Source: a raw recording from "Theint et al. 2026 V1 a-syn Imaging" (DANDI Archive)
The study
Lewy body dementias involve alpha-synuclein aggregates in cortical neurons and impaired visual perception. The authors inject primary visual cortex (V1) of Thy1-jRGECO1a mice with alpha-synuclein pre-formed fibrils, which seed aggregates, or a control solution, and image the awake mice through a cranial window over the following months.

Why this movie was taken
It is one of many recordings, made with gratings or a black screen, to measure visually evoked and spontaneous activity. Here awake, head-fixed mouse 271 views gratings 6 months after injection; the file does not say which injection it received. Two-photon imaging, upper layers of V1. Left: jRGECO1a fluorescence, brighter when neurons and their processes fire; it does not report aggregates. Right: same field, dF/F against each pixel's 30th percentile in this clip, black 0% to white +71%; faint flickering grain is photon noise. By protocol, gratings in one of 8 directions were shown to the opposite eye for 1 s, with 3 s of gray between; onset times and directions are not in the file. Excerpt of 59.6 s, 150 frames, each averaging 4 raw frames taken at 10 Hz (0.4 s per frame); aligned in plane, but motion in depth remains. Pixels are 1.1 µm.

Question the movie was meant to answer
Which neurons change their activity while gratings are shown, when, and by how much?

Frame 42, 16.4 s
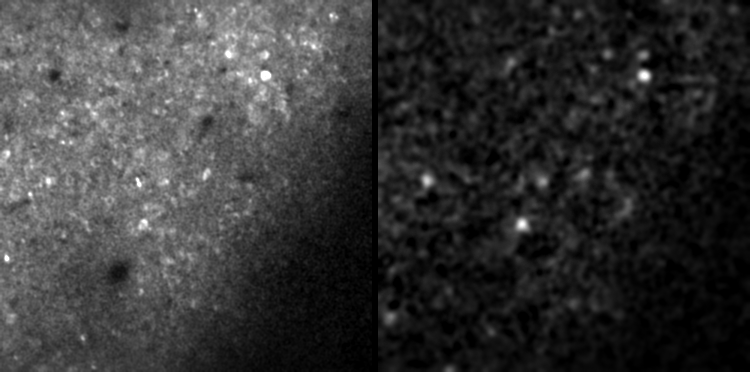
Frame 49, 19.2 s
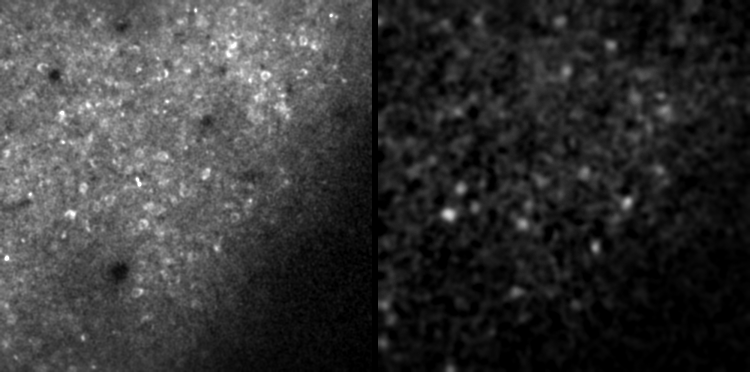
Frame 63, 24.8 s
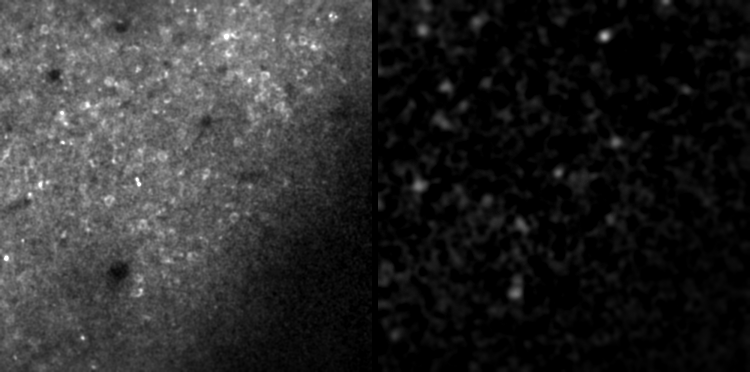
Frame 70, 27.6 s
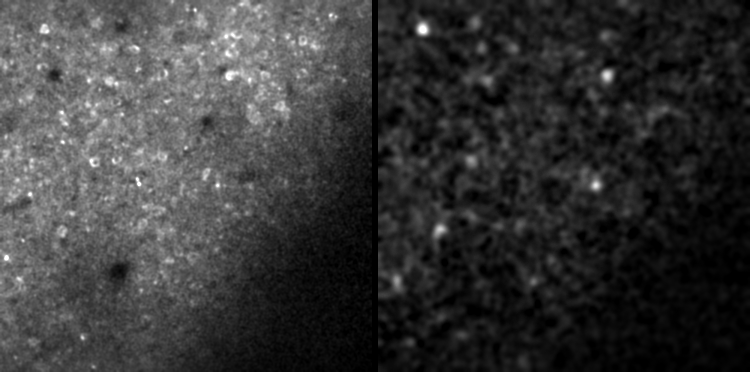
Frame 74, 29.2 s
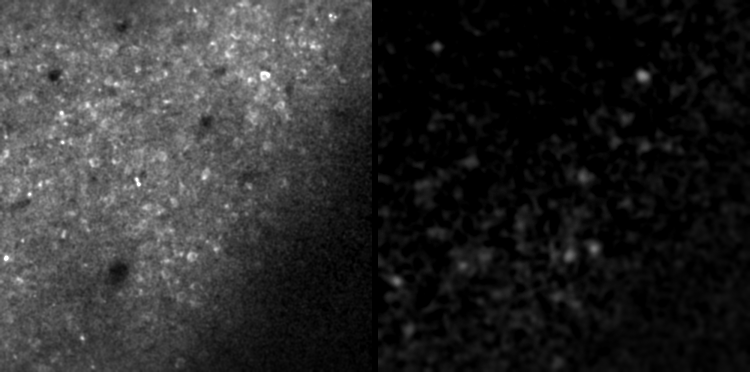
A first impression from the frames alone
The strongly correlated neuron pair lies at the two ends of a diagonal row that also shows elongated and dark-streak signals. Frames: the pair is active together at 16.4, 28.8 and 59.6 s. At 18.4 s a chain of small dF/F spots fills the gap between the two positions, almost on the straight line joining them. At 16.8 s the lower neuron is stretched along roughly that diagonal, and at 31.2 s a dark streak with a bright patch beside it lies on the same line. The notes treated the pair correlation (0.58) and the 31.2 s streak as separate. Inference: one linear structure, such as a capillary, a process or a fold of tissue that shifts in depth, may help create the shared signal. Otherwise this is a real row of coupled cells. The compact, very bright bursts still favour real firing in the two somata.

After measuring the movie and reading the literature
Two co-firing neurons, no sign of a link
Two nerve cells about 90 µm apart in a mouse's visual cortex brightened together in one minute of grating viewing, and the spots lined up between them looked like separate cells with their own timing rather than one fibre, vessel or fold, although depth movement could not be measured.

First, what is missing: no z-stack, raw 10 Hz trace or stimulus timing was available, and my motion measure mixes with firing and misses blur. A depth-moving structure is therefore disfavoured, not excluded.

The claim concerns one pair in one mouse. Neurons A and B, 90 µm apart, correlate at 0.61, above a circular-shift maximum of 0.29, in both halves of the clip. They are jointly bright in 19 of 150 frames. The light is soma-sized, and the pair ranks about 6th of 7,875, among pairs much further apart.

The chain at 18.4 s is real and straight: three of three spots lie within about 2 px of the line. They are separate bodies, one a ring-shaped soma, and correlate only 0.04-0.32 with either neuron. Against my reading, such tight alignment occurs in only 48 of 747 similar pairs (6%), although looser rows occur in 246.

The stretching at 16.8 s is a second cell beside A, which fires in frames 80-81 while A is weak. The dark patch at 31.2 s is a 6-7% dip, 6-12 px beside the line; 118 of 150 frames have a darker bar somewhere. Noise or a slight depth shift would both do.

The best direct test is the tissue between the cells. It follows the pair no better than parallel lines, and in the joint events rises 1.5%, within the parallel-line range, against 54% and 34% at the somata. A cell about 20 px off the line follows both.

In the one same-field movie, before a black screen, r is -0.07. This does not decide it: A is less active there, and the top 20 pairs fall from 0.59 to 0.10 on average.

Also against: r drops to 0.44-0.48 in the half of frames most like the mean, and to 0.38-0.42 after regressing out residual image components. Motion may inflate part of it.

Processing: averaging four raw frames blurs timing and can merge brief events into one frame. The dF/F smoothing merges A with its neighbour into a streak, and the zero floor exaggerates a small dip. The 60 s excerpt and choosing a top pair inflate r. None would create soma-shaped signals.

Seen: co-activity and separate bodies. Untested: cause. Strongly correlated pairs are known (nearest opened: PMC13012721); nothing is left as new. The source paper could not be opened, injection is unknown, and nothing here bears on alpha-synuclein.

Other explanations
Shared vessel, process or fold moving in depth as main cause: about 7%. For: tight alignment of three spots, lower r in frames most like the mean, residual component. Against: interior no better than parallel lines, no joining line seen, soma-sized signals.
Depth motion or state-linked brightness inflating part of r: about 35% as a contributor (0.61 to 0.38-0.42 after regression); not separable from activity here.
Real row of coupled cells: about 5%. The 3 row spots correlate 0.04-0.32 with the pair and, at 4 px radius, -0.08 to 0.02 with one another.
Neuropil bleed: unlikely; r 0.64 to 0.61 on subtraction, compact signals.
Dark patch: noise, or a small depth shift of a capillary or dendrite; undecided.

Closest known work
Nearest: PMC13012721 (opened, passages read): noise correlations over a million mouse visual-cortex pairs, including gratings, with a large positive tail, linked to signal correlation and receptive-field overlap, weakly to distance. Same: strongly correlated pairs at varied spacing. Differs: trial-resolved; here signal and noise correlation cannot be split. Left as new: nothing beyond this one example.
PMC8376248 (opened, passages): evoked and spontaneous ensembles in awake mouse visual cortex, stable or transient, tested with circular-shift surrogates. Differs: many sessions.
PMC4974656 (opened, passages): tuning similarity above its far-distance level up to 100 µm, length constant 38 µm. Differs: tuning not measurable here.
PMC8643497 (opened, passages): fibril-seeded mice have higher pair correlations in somatosensory cortex during whisking. Differs: group comparison; injection unknown here.
PMC7318612 (opened, passages): depth motion changes ~10 µm somata relatively little, boutons much more.

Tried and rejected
Grating cycle: weak population autocorrelation at lag 10 frames (0.22); removing the 10-frame phase mean leaves A-B r 0.59. Direction tuning not testable. Streak at two smoothing scales and with a mirrored bar: not exceptional. Local registration: shifts <=0.3 px at frame 79. Motion selection rejected as a clean test: similarity to the mean correlates -0.71 with mean ROI activity, -0.61 when masked. My first chance test for the row used a 5-px corridor (104 of 300); the stricter one gives 48 of 747, so I withdraw 'a third' as the whole answer. I also withdraw the dark movie as decisive.

